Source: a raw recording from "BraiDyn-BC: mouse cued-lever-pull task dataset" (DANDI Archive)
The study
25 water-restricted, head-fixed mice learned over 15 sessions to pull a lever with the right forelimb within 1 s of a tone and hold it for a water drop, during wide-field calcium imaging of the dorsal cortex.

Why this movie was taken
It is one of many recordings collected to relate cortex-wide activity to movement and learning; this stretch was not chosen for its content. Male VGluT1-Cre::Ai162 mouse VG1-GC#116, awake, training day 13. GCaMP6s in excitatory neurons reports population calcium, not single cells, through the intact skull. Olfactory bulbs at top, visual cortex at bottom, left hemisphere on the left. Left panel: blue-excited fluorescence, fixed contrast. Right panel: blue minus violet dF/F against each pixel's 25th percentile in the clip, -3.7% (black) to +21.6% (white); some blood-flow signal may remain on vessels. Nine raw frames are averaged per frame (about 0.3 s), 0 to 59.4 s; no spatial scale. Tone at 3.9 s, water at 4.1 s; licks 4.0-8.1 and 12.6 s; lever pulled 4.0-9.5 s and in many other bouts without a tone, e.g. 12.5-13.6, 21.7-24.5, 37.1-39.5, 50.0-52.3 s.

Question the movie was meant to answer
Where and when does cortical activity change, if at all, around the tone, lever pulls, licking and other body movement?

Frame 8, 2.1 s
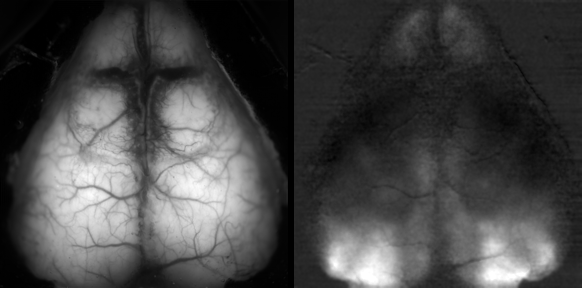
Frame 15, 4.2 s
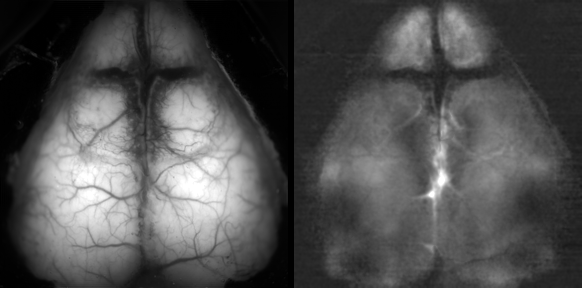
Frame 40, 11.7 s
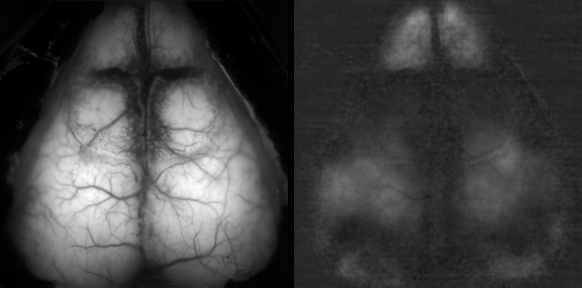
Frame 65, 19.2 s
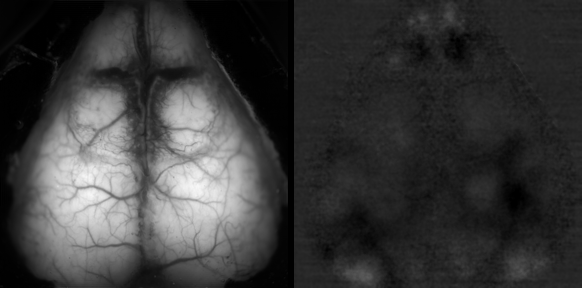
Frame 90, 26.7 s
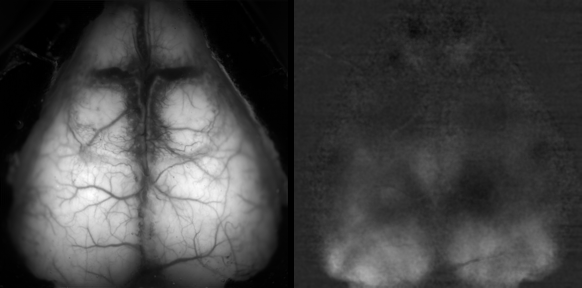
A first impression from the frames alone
Abrupt visual surges emerge while limb cortex is quiet, often in the second or so before self-initiated pulls. Seen: strong visual activity with dark or low limb cortex at 2.1, 3.3, 40.2, 44.1, 52.5 and 57.6 s. Logged pulls follow at 3.9-4.0, 40.8, 44.6, 53.9 and 57.8 s. The summary reports clustering before pulls in this minute, but not reliably in another session, and surges without pulls at rest. Inference: surges may mark alert stillness or an internal transition that makes movement more likely, without commanding it. Eye movement, blinking or recovery from movement suppression could give the same order.

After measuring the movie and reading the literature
Brief visual cortex surges, not shown predicting pulls
In head-fixed mice, visual cortex repeatedly brightens for about half a second, mostly between lever pulls, but in six one-minute movies these events did not predict the next pull better than the time since the last pull already does.

The link from visual surges to coming pulls, the first reader's main point, does not survive matching for pull rhythm, and the eye-movement test it needs could not be run because eye video was not available.

The surges themselves are real. In this minute visual cortex brightens 11 times for roughly half a second, by 8-20%; retrosplenial cortex and a medial motor spot rise too. The map is the same in uncorrected blue fluorescence, motion is at most 0.05 pixel and no frames repeat. Averaging to 0.3 s blurs onset times but cannot create the events.

Details in the first reader's list need repair: 2.1 and 3.3 s are one surge before a tone-cued pull, 52.5 s trails a pull, and six surges were missed, one inside a pull.

Surges recur in all five other movies, though one has only two. Across five task movies from four mice, 43 of 50 brief peaks fall between pulls against 33 expected (p=0.0009). That holds for brief peaks only: with broad rises included it is 46 of 65 against 43, because in two mice visual cortex also rises during movement. Quiet limb cortex is easy to see here, but at 0.16% against 1.2-1.4% at comparable pull-free moments it is not significant (p=0.09-0.14), and in another mouse limb cortex rises with the surge. Movement load is lower than average in every movie, reliably in two of six.

Do surges foreshadow pulls? Here 8 of 9 are followed by a pull within 1.5 s. But pulls come every few seconds, and moments equally long after a pull give 6.6 of 9 (p=0.19). The same mouse a day earlier gives 4 of 5 within 1 s against 3.6; three other mice 2 of 21 against 4.3; at rest 0 of 8. Pooling this mouse's two sessions leaves 10 of 14 against 8.2, and its surges do sit late in the gap, so a modest effect in this mouse is not excluded.

The trigger is untested. Darkness and eye shielding make image motion or light change unlikely, but saccades can drive mouse V1 by a non-visual route, and one-sided surges would fit that.

The source passages read do not describe these events. The nearest study opened found visual cortex the least informative about self-initiated pulls; spontaneous motifs and visual-retrosplenial co-activity are known. What remains is a modest description: brief visual-medial surges between pulls, whose order relative to pulling is largely what the pull rhythm predicts.

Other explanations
1. Surges raise pull probability or mark a pre-movement transition: 0.08 in general. For: same-mouse shift test 10 of 14 within 1 s vs 5.5, p=0.013 (one of four windows). Against: lag-matched p=0.19; 2 of 21 in other mice; 0 of 8 at rest.
2. Eye movement or blink triggers many surges: 0.4, compatible with the best explanation; untested. For: one-sided events in four of six movies (e.g. 31.8 s at rest, 20.0 vs 2.2%); non-visual saccade input to mouse V1 is published (PMC9534749). Against: recordings were in darkness, which weakens image motion; rates of 3.4-18.4 per min exceed the 3.1 saccades per min in that paper, under other conditions.
3. Recovery from movement suppression: 0.25 as a contributor. For: mean visual level 1.8% in pulls vs 4.0% outside here. Against: reversed in the other five movies (e.g. 7.0 vs 2.1%); surges continue long after movement at rest.
4. Light change or leaked excitation: 0.05. Darkness, head-plate shield, carbon-sealed gaps; no light record tested.
5. Tone anticipation: 0.05. 8 of 36 within 1.5 s before a tone vs 6.3, p=0.28.
6. Motion, blood-flow subtraction, averaging or excerpt artefact: <0.03 for the surges (a check raw blue map, a check motion). Choice of excerpt could produce the apparent pre-pull clustering: the one-minute clip has pulls in about half its frames.

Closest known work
NEAREST OPENED: PMC9671502 (passages): widefield activity before self-initiated lever pulls in mice. Same preparation type and question. It finds visual cortex the latest decoder of upcoming pulls, with least pre-movement variance change, in line with our null. Differs: no single visual surges in the passages read. Left as new: only a description of brief visual-medial surges between pulls in this dataset.
PMC5328594 (passages): spontaneous regional motifs and consensus networks in awake and anaesthetised mice; same kind of event, no lever task.
PMC12894671 (passages): spontaneous 5-Hz bouts in visual cortex, with co-occurring visual-retrosplenial bouts, voltage imaging; median spontaneous bout 480 ms (after drug). Our 0.3-s frames cannot resolve 5 Hz.
PMC9534749 and PMC10506534, passages: V1 saccade responses, including non-visual input; single cells.
PMC11209646 (passages): slow arousal coupling of cortex-wide voltage including V1.
PMC13738511 (abstract only): phase of a resting rotational mode at cue predicts lever pulling; cued pulls and a global mode.
PMC8186564 (abstract only; not opened): visual-to-motor cascades from sensory evidence without overt action.

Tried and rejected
Shift test within pull-free time (p=0.013, same mouse, 1 s): superseded because it ignores time since the last pull. Visual-dominant criterion (36 of 38): partly circular, so replaced by unfiltered brief peaks (43 of 50), with the any-width result (46 of 65, p=0.23) reported too. 'Load below 1 in most surge bins': rejected as weak, since 60-77% of all bins are. Limb-quiet test by shift and lag match: not significant in any movie. Windows 0.6-2.0 s and nine thresholds. Tone anticipation and mean movement suppression. Motion, saturation, raw blue. Not possible: pupil, eyelid, whisker, breathing.

